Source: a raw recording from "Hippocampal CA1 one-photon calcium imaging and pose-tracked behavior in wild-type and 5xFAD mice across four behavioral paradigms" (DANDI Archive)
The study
A collection of 201 miniscope sessions from 47 wild-type and 5xFAD (amyloid model of Alzheimer's disease) mice in open fields and a contextual fear task, made for asking how CA1 cells represent place, movement, objects and context across days, genotypes and treatments.

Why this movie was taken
It is one of many recordings, not chosen for its content. Female 5xFAD mouse F19, 11 months, moves freely on its first 5-min exposure to the chamber, before any shock or injection in this task. Dorsal CA1 is seen through a GRIN lens; GCaMP6s (AAV, CAG promoter) brightens as calcium rises. Left: fluorescence, fixed contrast. Right: local dF/F above each pixel's 30th percentile, diffuse background subtracted, 0 (black) to +22.3% (white); field-wide changes show only on the left. One-photon widefield, so out-of-focus light is included. Ten raw frames averaged per frame, about 0.34 s apart, 59.43 s, starting 209 s into the session; rigid motion correction, no bleaching correction stated; 2.5 µm pixels. No stimulus. Scored freezing 0.0-0.5 s only; motion index (2-s means) peaks at 6-10, 12-14 and 20-22 s, and is lowest at 0-2, 50-54 and 56-58 s.

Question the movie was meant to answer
Which places in the field change in calcium signal, when, and do changes bear any relation to the animal's movement?

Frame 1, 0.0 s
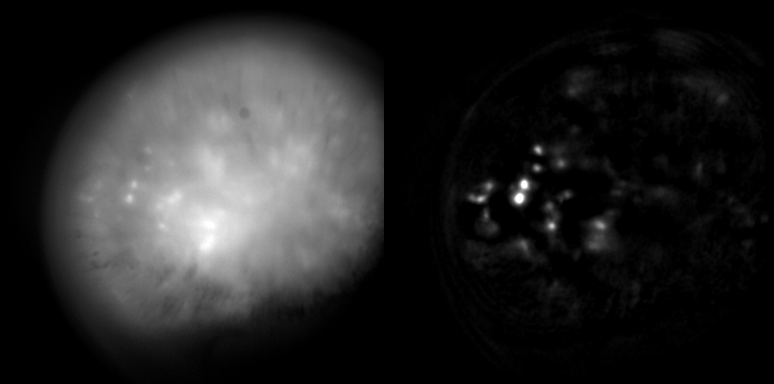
Dorsal CA1 is seen here through a GRIN lens as the mouse explores a new chamber. Its pyramidal cells, packed in a thin layer, integrate CA3 and entorhinal input under the control of local interneurons. In other work they fire sparsely, often in bursts tied to place, and also to movement or context. Spikes open voltage-gated calcium channels, and GCaMP6s reports the calcium entry with a decay of roughly a second or more, so brightness outlasts firing. The CAG promoter is not neuron-specific, so interneurons or astrocytes may contribute. At 11 months, 5xFAD mice normally carry heavy amyloid, which in other models leaves some cells hyperactive and others silent; plaques are not labelled here. The recording asks which cells change calcium, and whether they do so with movement.

Activity is already sparse and local while the mouse is nearly still, at the end of a brief scored freeze. Two neighbouring compact sources, probably somata, have the highest calcium above their own baselines, with weaker ones around them and toward the lens edge. Broader glows probably come from out-of-focus cells or neuropil. Most of the field is near baseline; dark surrounds around active cells could reflect background subtraction, so they are not evidence of inhibition. One frame cannot date these rises or link them to immobility.

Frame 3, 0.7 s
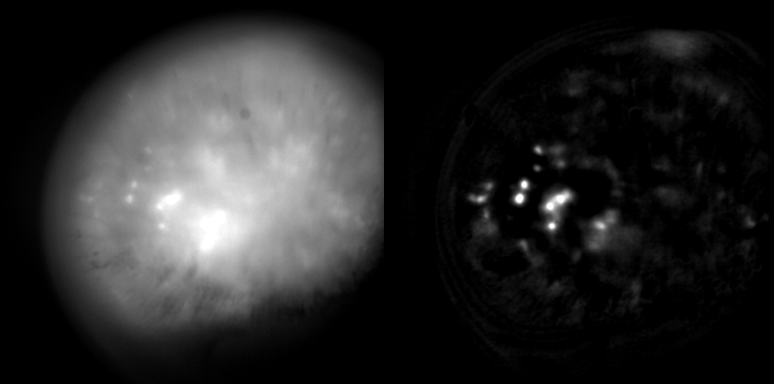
A small group of neighbouring CA1 cells has just become active. Beside the bright pair, a cluster that was faint at 0.0 s gains calcium by 0.3 s and more by 0.7 s, with at least two bright cores and a weaker extension merging into a short arc. A compact source just below it rises too. This steep climb suits GCaMP6s summing calcium over a burst of spikes, and is faster than most somatic astrocyte signals. Shared excitatory input or a brief population burst could recruit neighbours together, but scattered light may join the cells or exaggerate their synchrony.

The main rise begins in the 0.3 s frame, whose averaging spans the end of scored freezing, and one core is already above baseline at 0.0 s. Whether it starts just before or just after freezing ends cannot be resolved, but movement stays very low throughout. The original pair dims slightly, consistent with calcium clearing after earlier firing. The brightest patch nearby also brightens, though only modestly relative to its local baseline, so part of that gain is probably diffuse out-of-focus signal. Amyloid-related hyperactivity cannot be judged from one event.

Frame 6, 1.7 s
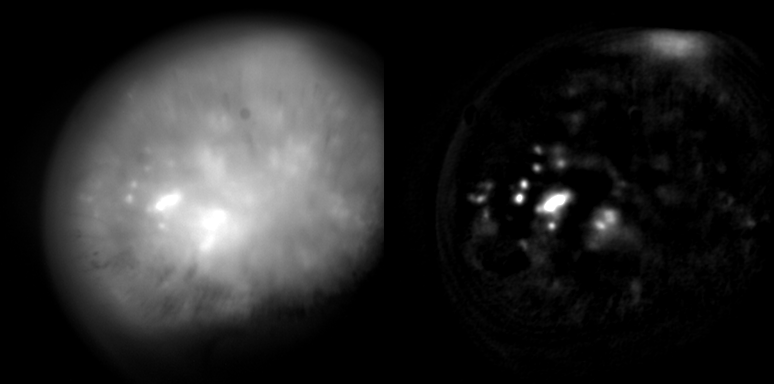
The neighbouring CA1 cells recruited in the first second keep gaining calcium. By 1.0 s their separate cores merge into one elongated signal, which is still spreading slightly at 1.7 s. A climb lasting over a second suggests repeated spikes or bursts, since GCaMP6s normally peaks within a few hundred milliseconds of brief firing. The display is saturated here, so neither the peak nor each cell's share can be read. The compact source just below instead fades, so the neighbours do not share one time course.

Within the brightest patch, two compact sources are now distinct, and one strengthens most from 1.3 s. This supports cellular activity there, beyond the diffuse light suggested earlier.

A broad glow at the lens edge also rises steadily. Without a cell-like core, it could be out-of-focus cells, neuropil or astrocytes, or slight tissue movement. All this builds while motion is near its lowest, so vigorous movement is not required.

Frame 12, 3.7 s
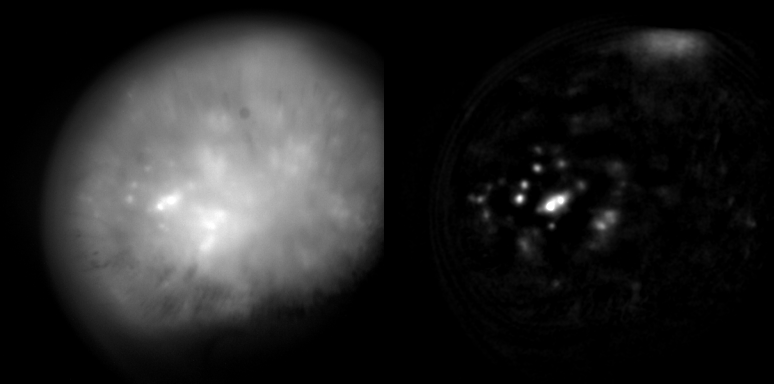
The recruited CA1 cells are now clearing calcium faster than it enters. Their merged signal stays saturated until about 2.0 s, then narrows, and by 3.4-3.7 s two cores stand apart again, confirming that at least two sources, probably neighbouring somata, made up the elongated signal. A decline over nearly two seconds suits pumps and exchangers removing calcium plus slow GCaMP6s unbinding, perhaps with some continued firing.

The two cores in the brightest patch and the glow around them also weaken. The compact source below the cluster keeps fading.

Not every cell follows this decline. A compact cell just beyond the original bright pair gains calcium until about 2.4 s and is also brighter in raw fluorescence, so it fires a burst of its own as the cluster peaks. A fainter source appears beside the cluster from about 3.0 s and strengthens by 3.7 s, as a broader one develops farther along the faint arc, so activity is probably passing to other cells.

The lens-edge glow plateaus around 2.0-2.7 s, then dims; its slow, coreless course still leaves its source open. No motion peak falls in this interval, so these changes cannot be tied to vigorous movement.

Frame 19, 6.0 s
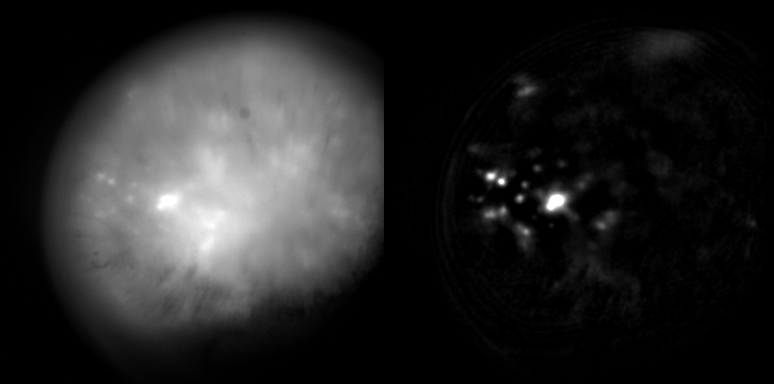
One of the two neighbouring CA1 cells fires again before it has cleared its first calcium load, while the other does not. Both cores decline until 4.7 s. The previously dimmer core then regains calcium by 5.0-5.4 s, saturates and dominates by 6.0 s; its neighbour at most pauses in its decline, and much of its apparent brightness is probably light spilling over. A fresh burst reopening calcium channels in one cell fits better than slow sensor decay, and it shows that neighbours which peaked together need not share later input.

Activity also reaches other cells one after another. A cell nearer the lens edge rises from 3.7 to 4.4 s, and its immediate neighbour is bright by 5.4 s, after a lag too long for a single synchronous burst. Another small group strengthens by 6.0 s, while several earlier sources fade. Successive place-related inputs could produce this turnover, but position is not shown. Thin streaks beside active cores could be dendrites or scattered light.

The lens-edge glow falls as a separate broad one appears elsewhere. The reactivation precedes the 6-10 s motion peak, so it may accompany movement onset but cannot be caused by that peak.

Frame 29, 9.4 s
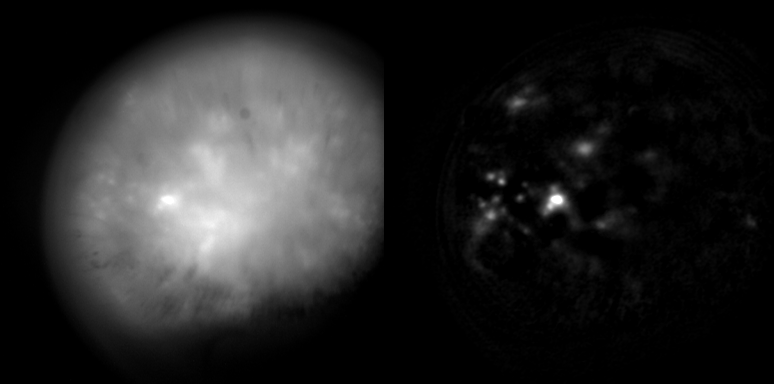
The mouse's strongest movement so far comes with turnover among CA1 cells, not a shared rise. In the recruited cluster one cell gains calcium again between about 6.4 and 7.4 s and stays saturated to 9.4 s, so it has added at least one more burst to its earlier load. Its neighbour loses calcium throughout. A small source beside them appears by 8.4 s. The successive pair nearer the lens edge fades together, as expected once firing stops.

Other sources take over at different times. One below that pair peaks around 7.4-7.7 s, while a broader, blurred source farther into the field emerges then and strengthens to 9.4 s, probably a deeper cell or several. A curved, coreless glow from 8.7 s could be neuropil, glia or tissue shift.

These opposite changes suit cell-specific inputs, perhaps changing position, better than a general movement signal, but one bout cannot separate them.

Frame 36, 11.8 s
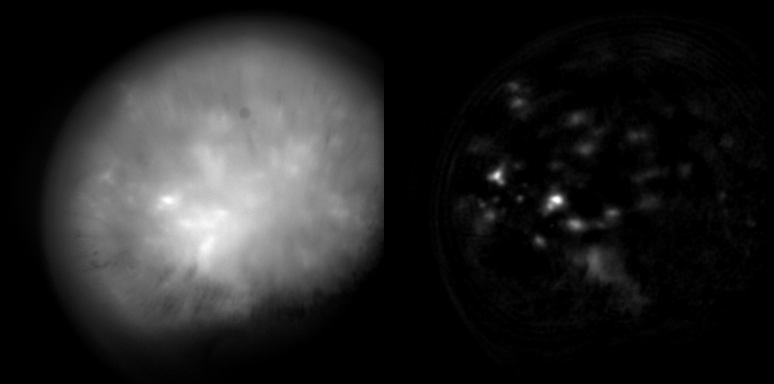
Several CA1 cells become active almost together as movement eases between its peaks at 6-10 and 12-14 s. Near the lens edge, two weakly active neighbours give way between 10.1 and 10.7 s to a much brighter three-lobed source, probably adjoining somata receiving a burst of spikes, which dims slightly by 11.8 s. Over the same step, sources emerge below the recruited cluster and along the edge of the brightest patch, and the latter keep strengthening. Shared input or a brief population burst could align them, though a small focus shift could also reveal several blurred sources at once.

Recruitment is still selective: the cluster's dominant cell slowly clears calcium as its saturated core shrinks, and the deeper source that rose during the movement fades.

A broad, coreless glow builds below the brightest patch from 10.7 s while the curved one disappears. Neuropil or deeper cells could produce it, but glia or tissue movement remain possible. This recruitment begins within about a second of one motion peak and before the next, so it does not track movement intensity moment by moment, but a delayed link remains possible.

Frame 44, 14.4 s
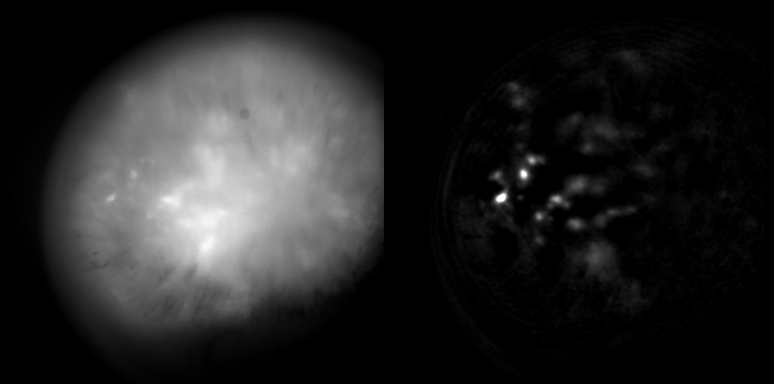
A second group of CA1 cells fires almost together, after most of the earlier group has spent this movement bout clearing calcium. From 11.8 to 13.4 s the three-lobed source, the recruited cluster's dominant cell and several blurred sources dim smoothly, as expected when firing stops or slows. Between 13.4 and 14.1 s, two compact cells beside the three-lobed source then jump to saturation, with a weaker neighbour; one was already faintly rising at 13.4 s. A small source below the cluster and a blurred one beside it appear in the same step.

The new cells are also bright in raw fluorescence, and the fading sources keep their places, so bursts of spikes explain this better than a focus shift. Shared input, perhaps as the mouse reaches a new position, could recruit them together.

The rise comes near the end of the 12-14 s motion peak, through most of which compact sources declined, so CA1 calcium again does not simply track movement intensity. The coreless glow below the brightest patch keeps building until about 13.4 s and weakens only afterwards, opposite to the cells above it; neuropil, glia or deeper cells remain possible sources.

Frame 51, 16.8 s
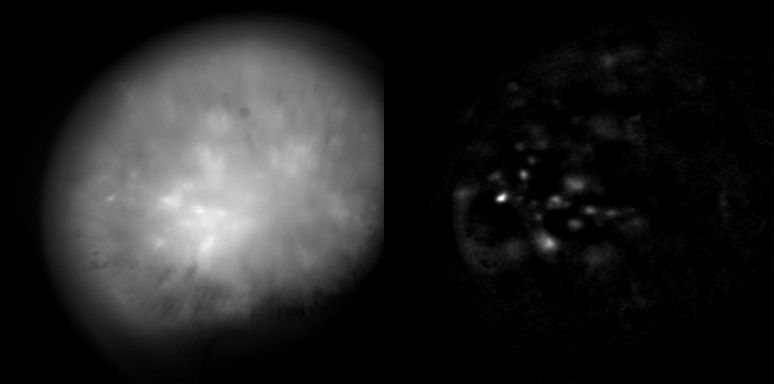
The two CA1 cells that fired almost together are now clearing calcium, but not equally. The one farther from the lens edge dims steadily from about 14.8 s. The other keeps a shrinking saturated core, so it took on a larger load or kept firing after their shared onset.

Activity moves to another cell or small group below the recruited cluster. A small source there is overtaken by a blurred neighbour that emerges at 14.8-15.1 s and climbs until 16.8 s, when raw fluorescence is brighter there too. That two-second climb fits repeated bursts, perhaps within a place field; slower astrocyte calcium is less likely but possible.

A compact source along the faint streak stands out only at 16.8 s. It may be a fresh burst, but the lens-edge glow, growing since 14.8 s, hollows into a rim in the same step, so a slight tissue or focus shift could contribute.

This handover occurs between motion peaks, so calcium build-up again does not require peak movement.

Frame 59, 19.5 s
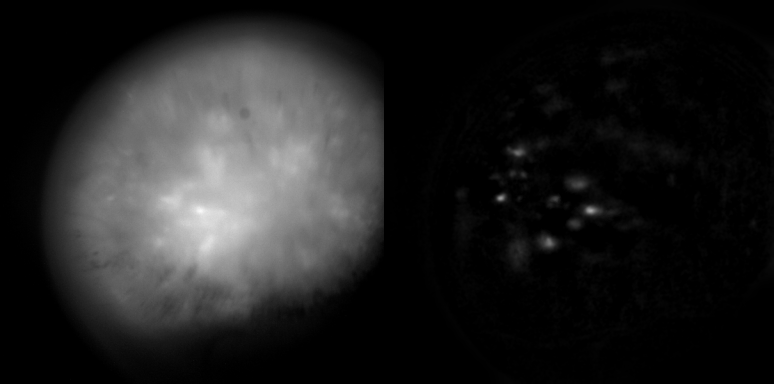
One CA1 cell or small group begins firing as most of its active neighbours keep clearing calcium. A compact source on the far side of the recently active pair is absent at 17.1 s, clear by 17.8 s and slightly dimmer from 18.5 s, suiting a brief burst. The pair's longer-lasting cell dims throughout, and the blurred source below the recruited cluster declines after about 17.8 s, so its repeated firing has probably stopped or slowed.

A compact cell in the brightest patch, at one end of the faint streak, instead gains calcium slowly from 17.8 to 19.5 s and also stands out in raw fluorescence. Gradual summation over several bursts is likely. A weaker source beside it along the streak fades, so the two do not simply brighten together.

The lens-edge rim mostly vanishes between 17.8 and 18.1 s while compact cells stay visible, favouring a tissue or focus shift for the rim over cellular activity. Both calcium rises begin before the 20-22 s motion peak.

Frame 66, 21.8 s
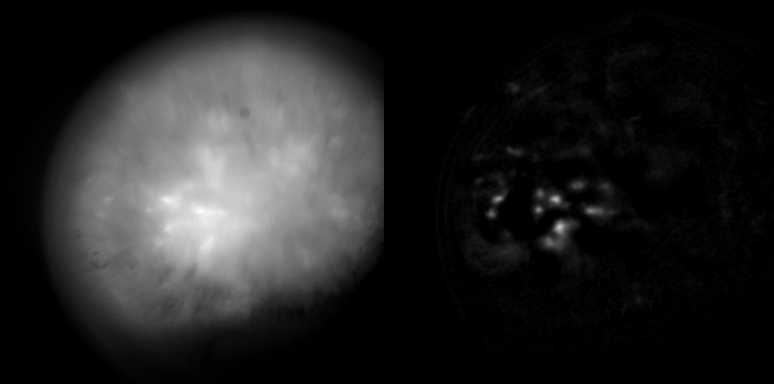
A new set of CA1 cells becomes active during the 20-22 s motion peak, in sequence rather than all at once. Little changes until 20.1 s. By 20.8 s, one compact source near the lens edge and another beside the brightest patch have gained calcium. A neighbour of the latter jumps by 21.2 s and brightens in raw fluorescence too, while a blurred source deeper in the field emerges. Below them, a source starts rising at 21.5 s and is intense by 21.8 s, when another compact cell also appears. Bursts spread over about a second suggest related but staggered inputs, perhaps as the mouse crosses new positions.

The cell on the faint streak slowly dims after 20.1 s, and an older source nearer the lens edge fades, so recruitment remains selective.

Unlike in the earlier bouts, active cells now increase during peak movement, so movement may contribute, but one match is weak evidence. The curved lens-edge glow at 21.8 s suggests a tissue or focus shift, so changes first seen then are less secure.

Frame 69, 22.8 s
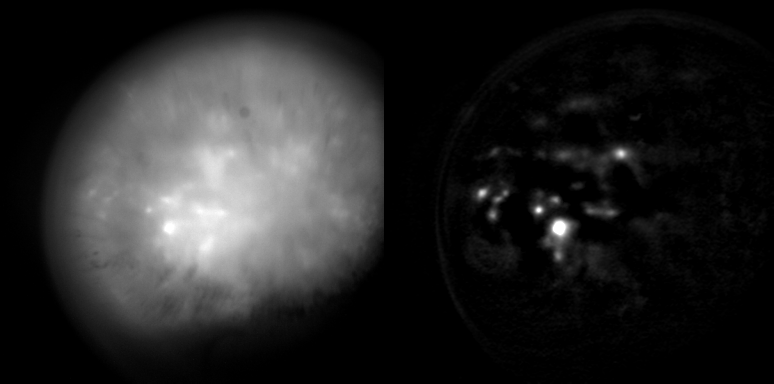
One CA1 cell is now firing hard as the sequence begun during the movement peak passes to further cells. The source that started rising at 21.5 s saturates by 22.2 s, and its core keeps widening to 22.8 s, a climb of over a second that suggests repeated bursts. Part of the widening is probably scattered light. A compact neighbour instead jumps by 22.2 s and then dims slightly, as a single brief burst would.

Two more cells climb steadily from 22.2 s, one near the lens edge and one well apart, beyond the recruited cluster. All four stand out in raw fluorescence, so these bursts are more secure than the 21.8 s changes alone. Two cells recruited earlier are meanwhile clearing calcium. The broad glows beyond the cluster and a faint lens-edge rim could still reflect a focus shift.

This build-up starts within the 20-22 s peak or less than a second after it, so with a slow sensor it fits a movement-related drive as well as staggered position-related input; one bout cannot separate them. 5xFAD hyperexcitability cannot be judged from one large response.

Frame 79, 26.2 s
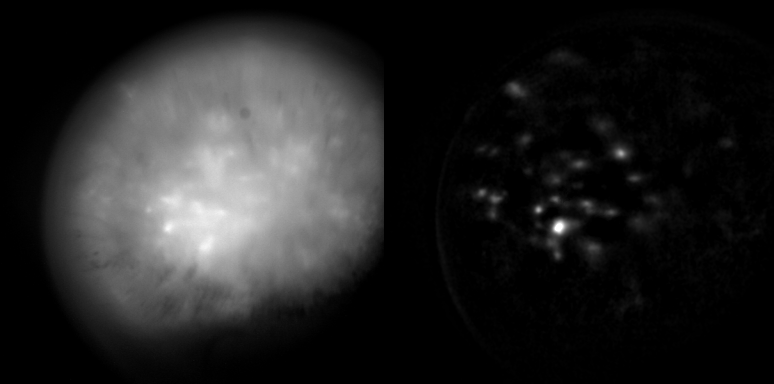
Most of the CA1 cells recruited during and just after the movement peak are now clearing calcium. The cell that had fired hardest stays saturated, but its core narrows from about 23.8 s, so continued bursts probably gave way to slow clearance of a large load. The well-separated cell beyond the recruited cluster dims smoothly over seconds. The dominant cell's compact neighbour dims too, apart from a small renewed rise near 24.2 s, as a short second burst would give.

A few cells join first. By 23.5 s two small sources emerge near the separate cell and a blurred one appears beside the dominant cell; another within the lens-edge group gains calcium to 23.8 s. A cell in the brightest patch strengthens last, around 24.5 s. These then fade gradually, suiting brief bursts.

A blurred source near the lens edge rises from 24.5 to 26.2 s, probably deeper cells, though glia or neuropil are possible. Several faint sources appear together at 26.2 s, too recent to separate a shared burst from a focus shift. The mouse moves strongly again at 24-26 s, nearly as much as at 6-8 s, yet few cells are recruited, so strong movement alone does not raise activity at once.

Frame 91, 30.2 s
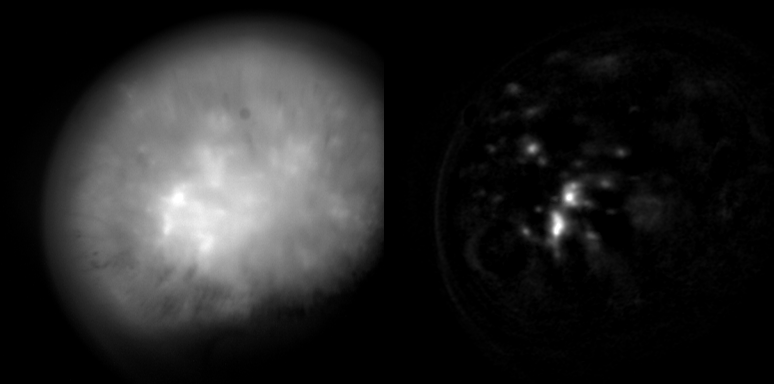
CA1 cells go from mostly clearing calcium to firing a new, strong set of bursts. Until about 28.9 s the dominant cell dims slowly. Most fainter sources seen at 26.2 s keep their places and fade over two to three seconds, which suits calcium clearance better than a focus shift.

Recruitment then proceeds in steps. A diffuse patch at 26.9 s, probably deeper cells or neuropil, gives way by 28.2 s to a compact source at its margin. A neighbouring source jumps by 29.5 s, while the first weakens. Another source near the dominant cell strengthens by 29.5 s and becomes intense by 30.2 s. The dominant cell's signal simultaneously elongates: calcium climbs about sevenfold at its adjoining end from 29.2 to 30.2 s, while the dominant cell itself gains little. An adjoining cell has therefore probably fired, and its scattered light may account for the dominant cell's small rise.

Both late rises are clear in raw fluorescence, supporting bursts, although a curved lens-edge glow and a broad patch farther into the field suggest some tissue or focus shift. They come during and at the end of a strong movement bout at 28-30 s, comparable to that at 6-8 s. Movement may therefore contribute, as may position-related input; one bout cannot separate them.

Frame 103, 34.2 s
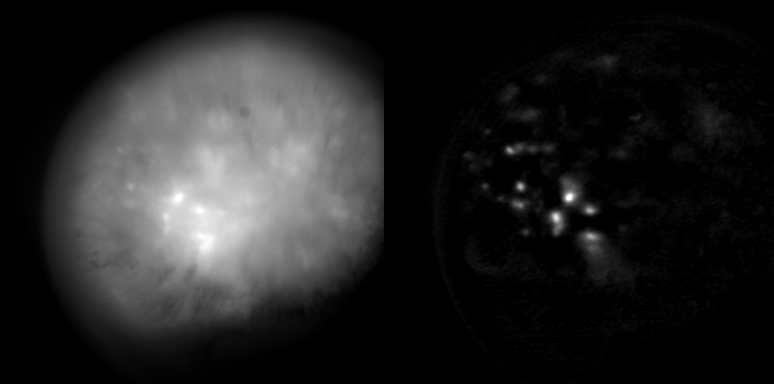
CA1 cells keep firing in a relay, with new bursts starting as earlier ones clear. The source that became intense at 30.2 s saturates and widens by 30.9 s, then its core narrows from about 32.2 s, suiting a short run of bursts followed by calcium clearance. In the neighbouring elongated signal, one end gains calcium again between 31.6 and 32.6 s while the other, the dominant cell, only declines, which confirms two adjoining cells with separate firing.

A cell nearer the lens edge appears at 30.9 s, saturates by 31.6 s and fades over the next few seconds, probably after a brief strong burst. A row of sources near it emerges from 32.2 s, then a compact cell beside the bright pair strengthens from 32.6 to 34.2 s; all three recruitments stay local.

At 34.2 s a source in the brightest patch intensifies with a fan-shaped glow, also bright in raw fluorescence. Dendrites, neuropil or deeper cells could produce the fan, but a simultaneous faint glow farther away leaves a focus shift possible. The first bursts come as movement eases at 30-32 s and the later ones as it strengthens at 32-34 s, so the relay spans both and cannot be assigned to either.

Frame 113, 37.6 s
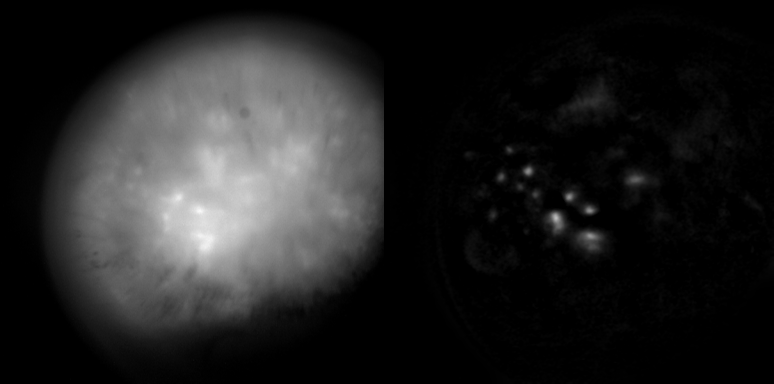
Most of the active CA1 cells are clearing calcium, while a few others begin new bursts. The source that became intense at 30.2 s dims smoothly along with its surrounding glow, and the row nearer the lens edge fades too, as expected once firing slows. A compact cell appears beside that source's neighbours by 34.9 s and fades within about two seconds, suiting a brief burst.

In the brightest patch, a second lobe strengthens by 34.9 s, so two adjoining cells probably fire there. Their cores outlast the fan, which mostly fades by 36.6 s; it was therefore partly separate from them, perhaps neuropil or deeper cells. A blurred source beyond the cluster climbs from 34.9 to 35.9 s and persists, suggesting sustained firing by deeper cells.

Between 36.9 and 37.6 s, two compact cells appear nearer the lens edge, the brighter also visible in raw fluorescence, and the elongated pair regains some calcium. A fresh burst is likely, but a broad glow and an altered lens-edge rim in the same step suggest some focus shift. No motion peak is listed here.

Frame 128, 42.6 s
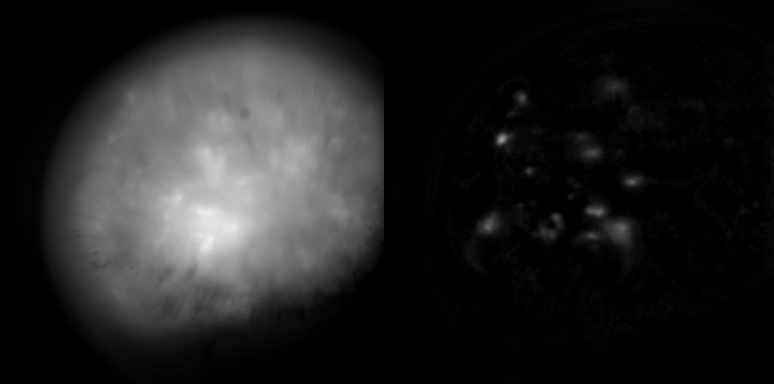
CA1 cells continue to relay activity, with a strong burst in one cell clearing as blurrier neighbours take over. The brighter compact cell that appeared at 37.6 s saturates by 38.3 s, also stands out in raw fluorescence, then dims smoothly for about four seconds without moving. This confirms a cellular burst there rather than a focus shift. The smaller cells around it mostly fade, as do the cores in the brightest patch. The elongated pair breaks into a ragged ring around a dark centre, so adjoining cells or neuropil probably retain calcium after its main core clears.

New sources start separately: one toward the lens edge by 39.3-40.3 s, then another beside it and a blurred one deeper in the field by 41.0 s. The second of these sharpens and brightens at 42.6 s, suggesting renewed firing. A broad patch beside the brightest patch builds from about 39.6 s and strengthens again near 42.0 s; deeper cells, neuropil or glia could supply it. A lens-edge source reappears at 42.0 s with a curved rim, so a focus shift may contribute. The mouse moves at a steady, moderate level from 38 to 42 s, so this turnover has no distinct movement bout to match.

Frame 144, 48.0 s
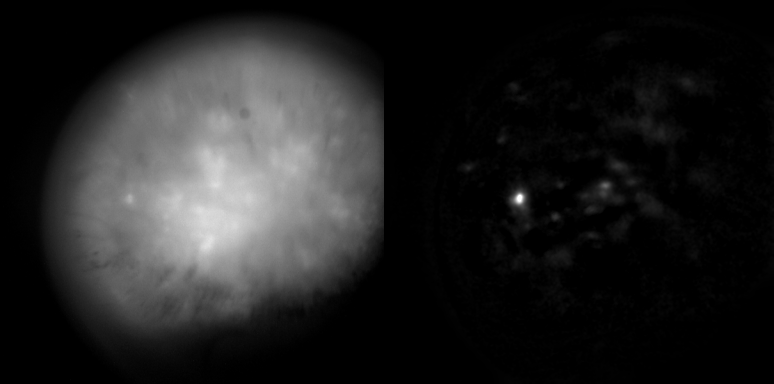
Most CA1 cells spend this interval clearing calcium, until one cell that was active in the opening seconds and then largely silent fires a new, strong burst. The compact cell nearer the lens edge that had sharpened at 42.6 s dims steadily in place, and the ragged ring and the broad patch beside the brightest patch fade over about five seconds. Such slow loss suits calcium removal with occasional further firing, though glia could still supply the broad patch.

One cell deeper in the field starts its own burst during this decline: it is faint at 43.6 s, bright by 44.3 s and then slowly clears. Between 47.0 and 48.0 s, a cell between the ring and the lens edge goes from undetectable to saturated and stands out in raw fluorescence. It sits within half a micrometre of one of the first bright pair, so it is probably the same neuron, which had shown little calcium since about 14 s. So fast, compact and isolated a rise favours a burst in one neuron, probably from cell-specific input.

The lens-edge rim fades, returns briefly at 46.3 s and fades again, supporting a tissue or focus shift there. The diffuse glows farther into the field at 48.0 s are equally uncertain. Movement is below the clip's median throughout, so strong firing does not require a peak.

